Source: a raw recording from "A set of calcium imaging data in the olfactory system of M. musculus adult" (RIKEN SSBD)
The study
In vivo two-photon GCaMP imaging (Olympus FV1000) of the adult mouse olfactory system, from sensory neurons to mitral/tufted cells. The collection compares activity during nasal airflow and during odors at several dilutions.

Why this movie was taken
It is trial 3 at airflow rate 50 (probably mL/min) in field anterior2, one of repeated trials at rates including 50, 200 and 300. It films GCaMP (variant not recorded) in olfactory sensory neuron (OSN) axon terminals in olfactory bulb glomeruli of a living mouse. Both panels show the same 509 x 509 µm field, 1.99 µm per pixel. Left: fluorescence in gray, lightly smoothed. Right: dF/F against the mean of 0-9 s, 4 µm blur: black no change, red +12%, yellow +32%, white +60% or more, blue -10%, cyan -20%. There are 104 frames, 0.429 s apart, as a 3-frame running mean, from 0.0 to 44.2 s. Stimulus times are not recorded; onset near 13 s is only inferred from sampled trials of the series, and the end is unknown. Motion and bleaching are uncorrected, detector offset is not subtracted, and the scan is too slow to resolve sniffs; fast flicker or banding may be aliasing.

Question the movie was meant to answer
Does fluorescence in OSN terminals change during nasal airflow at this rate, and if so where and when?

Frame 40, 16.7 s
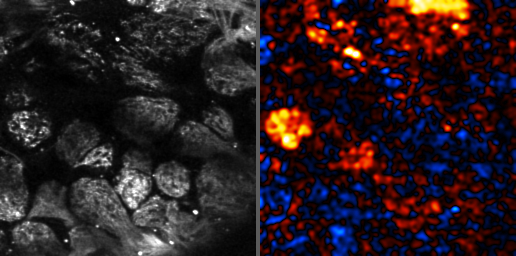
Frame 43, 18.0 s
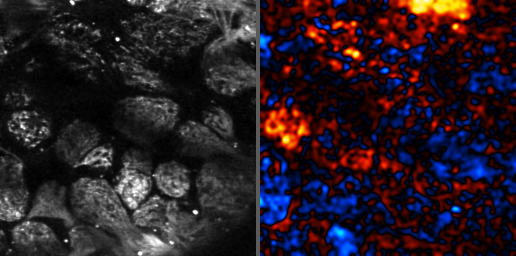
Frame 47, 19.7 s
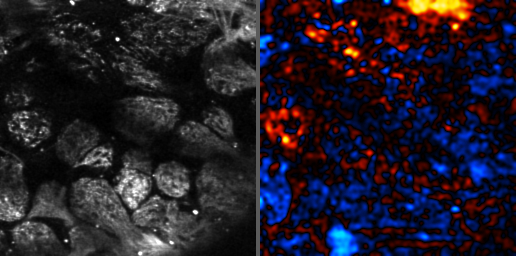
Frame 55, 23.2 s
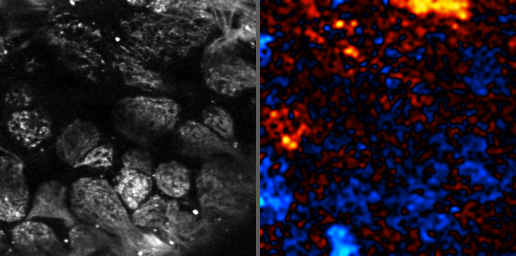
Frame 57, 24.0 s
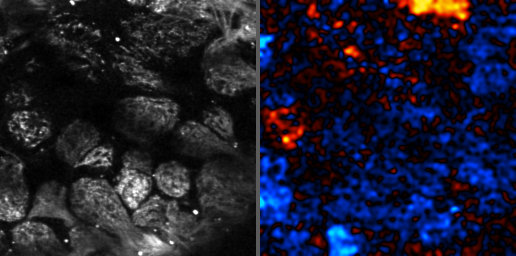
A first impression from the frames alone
One glomerulus loses fluorescence during the probable airflow and recovers afterwards. Seen: it falls within its outline from 16.3-16.7 s, stays about 15% below baseline at 19.7-24.0 s while most neighbours stay within a few percent, and is almost back at 27.5 s. The notes find it in every trial examined. Its fall starts about 2-3 s after the fast responders switch on. Known: terminals carry resting calcium that can fall. Inference: suppressed resting activity of this receptor channel, or delayed inhibition. A repeatable blood-absorption or depth change at this place remains possible.

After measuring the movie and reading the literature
One smell-input cluster dims during nasal airflow
In all six recordings checked, from one mouse, the same cluster of smell-nerve endings became dimmer for about nine seconds around the presumed nasal airflow, which probably means that its resting activity was turned down, although the cause is untested.

Sensory neurons that share an odorant receptor converge on one glomerulus, so a glomerulus that dims may report that a whole input channel has been turned down. What cannot be tested here comes first: there is no calcium-independent dye, stimulus log, no-flow control or depth stack. The dimming is seen; calcium, airflow and mechanism are inferred.

The dimming is real and repeatable. One glomerulus at the lower image edge falls in 6 of 6 movies of one field in one mouse. In the four rate-50 trials it falls by 21.4-22.0%, further than any of 1408-1437 same-size patches per trial, whose lowest values are -11.8 to -15.0%. The fall is even inside the glomerulus and gone 8-12 µm beyond its border. It starts at 15.9-17.2 s, after the fast glomerulus at 13.7 s, and is half recovered at 25.7-27.0 s, close to the switch-off of a sustained responder.

Several measurements go against a clean story. A left-edge glomerulus falls 5-10% and an upper-left patch 15-19%, so it is not alone. Two bright spots beside the glomerulus also dip: early in all four rate-50 trials, and by 14-39% at rates 200 and 300. A small depth shift therefore probably occurs. At rate 50 it seems too small: twice the mean spot change gives +1.5 to -8.0%, against about -22% seen, and the spots predict no fall when fitted outside the flow window, though that fit is weak. At rate 200 the same worst case gives -30.0% against -31.8%, so I withdraw the larger dips at higher flow (-31.8 and -45.6%, one trial each) as evidence of grading. Internal contrast also falls to 0.71-0.77, which reduced calcium or defocus could produce. The late overshoot is shared in part by a spot and is not counted.

Frame averaging blurs timing by about 0.4 s but cannot create a nine-second dip; the unknown black level affects the percentage only.

The best explanation is lower resting calcium in this receptor channel, about 75%. Flow may remove an ambient odor, bring an inhibitory trace odor, act mechanically, or recruit presynaptic inhibition. The reader's 'suppressed resting activity or delayed inhibition' is plausible, not shown.

The nearest paper I opened, PMC7335155, already reports inhibitory responses in mouse OSN glomeruli to odors, and clean-air suppression is known in tufted cells (PMC6597857). Only the absence of an intentionally added odor is left as new. The likely source paper and Inagaki et al. 2020 could not be opened, so this is a search gap, not evidence of novelty.

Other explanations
1. Depth or focus change, about 15% as the main cause at rate 50. FOR: adjacent spots dip at 17-20 s in 4 of 4 trials, and by 14-39% at rates 200 and 300. AGAINST: regressing the glomerulus on both spots outside the flow window predicts +1.8 to +4.2% where -21.4 to -22.0% is seen, and even twice the mean spot change gives only +1.5 to -8.0%; pattern r is 0.97-0.98. That regression is weak (r2 0.26-0.67, coefficients change sign) and no known depth step validated it; the earlier depth-proxy test was also unvalidated. At rate 200 twice the spot change is -30.0% against -31.8% seen, so focus could explain nearly all of that trial; at rate 300 it is -18.9% against -45.6%. Alternatively the spots may contain sensor from the same axons; untested.
2. Blood absorption, about 5%. FOR: slow. AGAINST: even interior, edge at the glomerular border, abutting tissue near 0%. No vessel map.
3. Undershoot after excitation, about 5%. FOR: small preceding rise at rate 50. AGAINST: no such rise at rate 200 or 300.
4. Bleaching, lateral drift, saturation, display, averaging, under 2%. The signal recovers; lateral shift is at most 0.2 px at rate 50; 0.1% of pixels are saturated; the dip is in both panels. The 3-frame mean can blur timing by about 0.4 s but cannot make a nine-second dip. An unknown black level can change the percentage, not the sign.

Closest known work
Nearest opened: PMC7335155 (Zak 2020; passages read). Same: mouse OSN terminals in glomeruli, and it states that inhibitory responses are more easily detected in glomeruli than in OSN cell bodies. Differs: odors in a constant carrier stream. What is left as new is only that no odor was intentionally added (per the record).
Inagaki, Iwata, Iwamoto and Imai 2020, Cell Reports, 'Widespread inhibition, antagonism, and synergy in mouse olfactory sensory neurons in vivo': NOT opened, seen only as a citation. Its title implies the same class of response.
PMC6597857 (passages read): suppression linked to inhaling clean air in tufted and mitral cells; the text gives suppression in 21 of 231 superficial tufted and 2 of 89 mitral cells. Differs: postsynaptic cells.
PMC3027679 (passages read): in rat, nasal airflow gives mitral/tufted cells a respiration-related pattern. Differs: no OSN terminals imaged.
PMC5676773 (abstract only): Drosophila odors inhibit OSNs by reducing constitutive receptor activity.
PMC11021479 (passages read): odor-suppressed boutons of cortical feedback axons, not OSNs.

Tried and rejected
Rejected at rate 50: lateral drift, bleaching, diffuse shading, chance among same-size patches. Focus as sole cause is unlikely but not excluded. Dropped: grading with flow (one trial each, spots dim, focus could cover the rate-200 value); the late overshoot as a rebound (left spot rises too); baseline differences between trials as variable resting activity (spots differ too). Not accepted: that only one place falls, or that the lag shows delayed inhibition. At rate 300 the crossing is at 14.2 s, but that difference trace was already about -5% beforehand, so its exact onset is uncertain.

